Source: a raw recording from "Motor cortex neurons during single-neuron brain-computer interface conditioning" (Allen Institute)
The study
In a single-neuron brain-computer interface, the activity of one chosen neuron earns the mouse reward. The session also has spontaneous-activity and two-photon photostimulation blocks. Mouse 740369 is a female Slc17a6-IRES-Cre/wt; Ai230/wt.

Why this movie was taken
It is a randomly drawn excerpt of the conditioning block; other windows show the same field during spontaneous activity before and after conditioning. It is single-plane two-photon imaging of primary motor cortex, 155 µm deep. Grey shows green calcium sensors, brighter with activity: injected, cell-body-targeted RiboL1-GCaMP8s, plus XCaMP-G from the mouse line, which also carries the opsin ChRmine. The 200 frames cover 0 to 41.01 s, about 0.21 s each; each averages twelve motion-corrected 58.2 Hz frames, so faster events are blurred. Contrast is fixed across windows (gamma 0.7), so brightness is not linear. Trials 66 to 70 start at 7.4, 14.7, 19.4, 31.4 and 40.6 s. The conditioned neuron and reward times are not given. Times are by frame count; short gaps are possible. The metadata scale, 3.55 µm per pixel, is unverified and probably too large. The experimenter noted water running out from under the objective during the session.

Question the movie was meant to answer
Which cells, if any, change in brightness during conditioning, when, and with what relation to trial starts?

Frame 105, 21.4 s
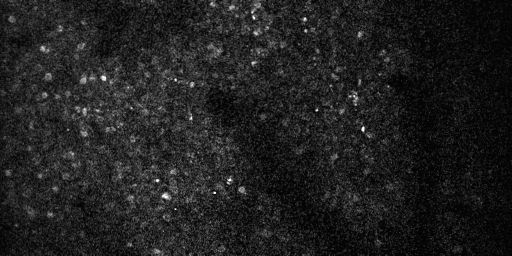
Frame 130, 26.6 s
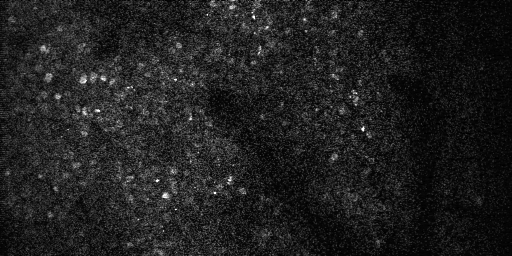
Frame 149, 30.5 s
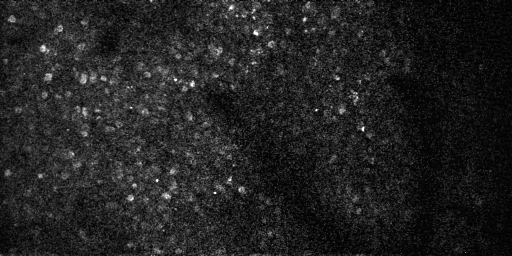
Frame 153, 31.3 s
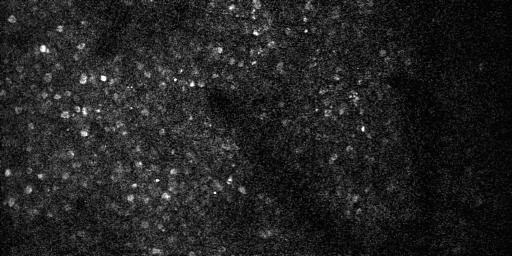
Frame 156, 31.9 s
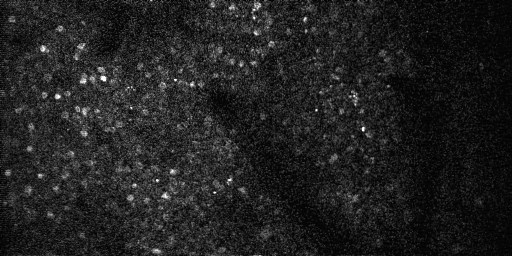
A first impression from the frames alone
A soma the notes do not mention stays raised for about 9 s in the long population lull and dims as the shared rise before trial 69 peaks. Frames: this soma is faint or absent at most earlier times, clear by about 21.0 s, bright from about 24.5 to 30.5 s, and clearly weaker by 31.3 to 31.9 s. That spans most of trial 68 (19.4 to 31.4 s), the longest full trial in the excerpt, when the population average is near its lowest. Established: a single burst reported by GCaMP8s should clear much faster, so such a long plateau suggests repeated spiking or very slow calcium handling. Inference: the cell could be tied to waiting or a low-arousal state, or be released from inhibition when the others fall quiet. Slow refocusing of this one cell is the main alternative. Only one episode is visible.

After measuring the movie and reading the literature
A motor cortex cell busy through one trial
One mouse motor-cortex cell brightened in three waves during the longest of four complete trials in a short clip and faded as the next trial began; this looks like repeated activity rather than a focus change, and its cause and any link to waiting are untested.

What cannot be tested comes first. Whether this cell is tied to waiting, missed trials or arousal needs more long trials, reward times and behaviour. This excerpt has one long trial, and the two spontaneous movies have none. Spikes and depth were not recorded.

What is seen is one cell at about x=49, y=77. It is above threshold for 88% of trial 68 but only 3%, 26% and 11% of trials 66, 67 and 69. It peaks at 30.5 s and is falling when the shared rise peaks at 31.3 s.

It is not a 9-second plateau. There are three bouts, at 20.2-23.1, 23.7-24.9 and 25.6-31.8 s, and earlier activity, most clearly at 15.3-16.3 s. Four of five bouts decay with a time constant near half a second; the last gives about one second. Published sensor kinetics are fast too. Continuing calcium entry, most simply repeated spiking, is therefore inferred.

Such durations are ordinary: 22 of 166 other spots, or 20 of 152 when spaced apart, have runs as long.

A focus change was tested three ways. Among the quieter half of the spots, the lull image matches the other epochs as well as they match each other (0.978 and 0.982 against 0.983), and drift towards the other movies' images does not follow the cell. Bright puncta hold their level. Against this reading, the all-spot comparison does differ (0.94 against 0.98), vertical shift correlates with the cell (r=0.42, p=0.03, though under 0.08 px), and one neighbour also rises. Only a depth stack would settle it.

Quiet in the other cells is not sufficient. The population is as low at 17-19.2 and 39-40.6 s, when this cell is at rest, and the 15.3-s burst came during a population rise. The whole-movie correlation is -0.16 (p=0.63), and counts of cells moving with or against it are within chance. One of four population components correlates (p=0.02), too weak after four tests.

Averaging twelve frames blurs separate bursts and could make bouts look like a plateau. Gamma compresses peaks but was undone. Motion correction left sub-0.1-px residuals. A random 41-s excerpt can catch one long bout by chance, so it cannot show a link to trial length. None of these would create a threefold rise in one soma.

The record has no paper. The nearest opened work, PMC12991118, describes the task and epoch-tuned neurons. What is left here is one cell in one trial: a new case of a known kind.

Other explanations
1. Slow refocusing, about 4%. Against: across the quieter half of the spots (target excluded) the lull image matches the earlier and later epochs as well as those match each other (0.978 and 0.982 vs 0.983; split-half 0.98), and image change towards windows 2 and 3 does not follow the cell (r=0.06 and 0.24; p=0.89 and 0.11). Eight bright puncta stay at 0.85-1.06 of reference. For: with all spots included the lull image does differ (0.938-0.945 vs 0.977), explained by the spots whose activity changes, though that mask was chosen from activity; vertical shift correlates with the cell (r=0.42, p=0.03), but is under 0.08 px; one neighbour at (47,61) also rises 2.4 noise units, while (58,66), (68,93) and (43,48) fall. No depth stack.
2. Slow calcium or sensor handling, about 4%. Against: the half-second decays. For: the last decay is slower.
3. Release when others fall quiet, or low arousal, about 15% as a contributor. Against: raised in the trial-68 lull, weakly at 5-7 s (34), but at rest at 17-19.2 s (22.6) and 39-40.6 s (22.7), where the population is as low; its 15.3-s burst came during a population rise; whole-movie r=-0.16, p=0.63; numbers of correlated and anticorrelated spots within chance. For: 19 spots fall in the lull; component 2 of four tested correlates (r=-0.47, p=0.02 uncorrected, not surviving four tests).
4. Waiting or a long or missed trial, about 20%. For: 88% of trial 68. Against: 1 trial only; mostly silent in the 7.3-s and 9.2-s trials; whether trial 68 was missed is unknown.
5. It is the conditioned neuron, about 5%. Silent through trial 66, which at 7.3 s would be a hit if the related preprint's 10-s limit applied here (inference).

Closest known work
Nearest: PMC12991118 (opened, passages). Same: single-neuron control task, layer 2/3 of mouse motor cortex, neurons tuned to pretrial, early, late and reward epochs, with pretrial population activity persisting until trial start. Differs: mean tuning, with pretrial response computed after hit trials only. Left as new here: only one cell's bouts through one 12-s trial, which is not a general result.
PMC10060165 (opened, passages): jGCaMP8s half-decay of about 198 ms in a fly assay, consistent with fast clearing; untethered sensor, other preparation.
PMC12095750 (opened, passages): motor-cortex corticothalamic cells more active outside movement; layer 6, movement measured.
PMC4451462 (opened, passages): layer 5B cells enhanced or suppressed by movement; its 8 L2/3 cells did not change rate, which speaks mildly against a simple rest-active reading.
PMC9899252 (abstract only): Ribo-tagged jGCaMP8 lacks neuropil signal.

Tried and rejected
Single plateau (three bouts); unique duration (20 of 152 spaced spots as long); focus change (quiet-spot test); repeated frames; saturation; ring contamination (2.5%); slow clearance; opposition to the population mean (p=0.63); excess of correlated or anticorrelated cells (within null); fixed trial-start response (bursts after starts 67 and 68, not after 66; weak after 69); switch locked to trial start (broad boundary scan). Method limits: the drift part of a check failed and was redone; the whole-image shifts of exactly zero in a check were not used as evidence; some detected spots may be parts of one cell, hence the 10-px recount.

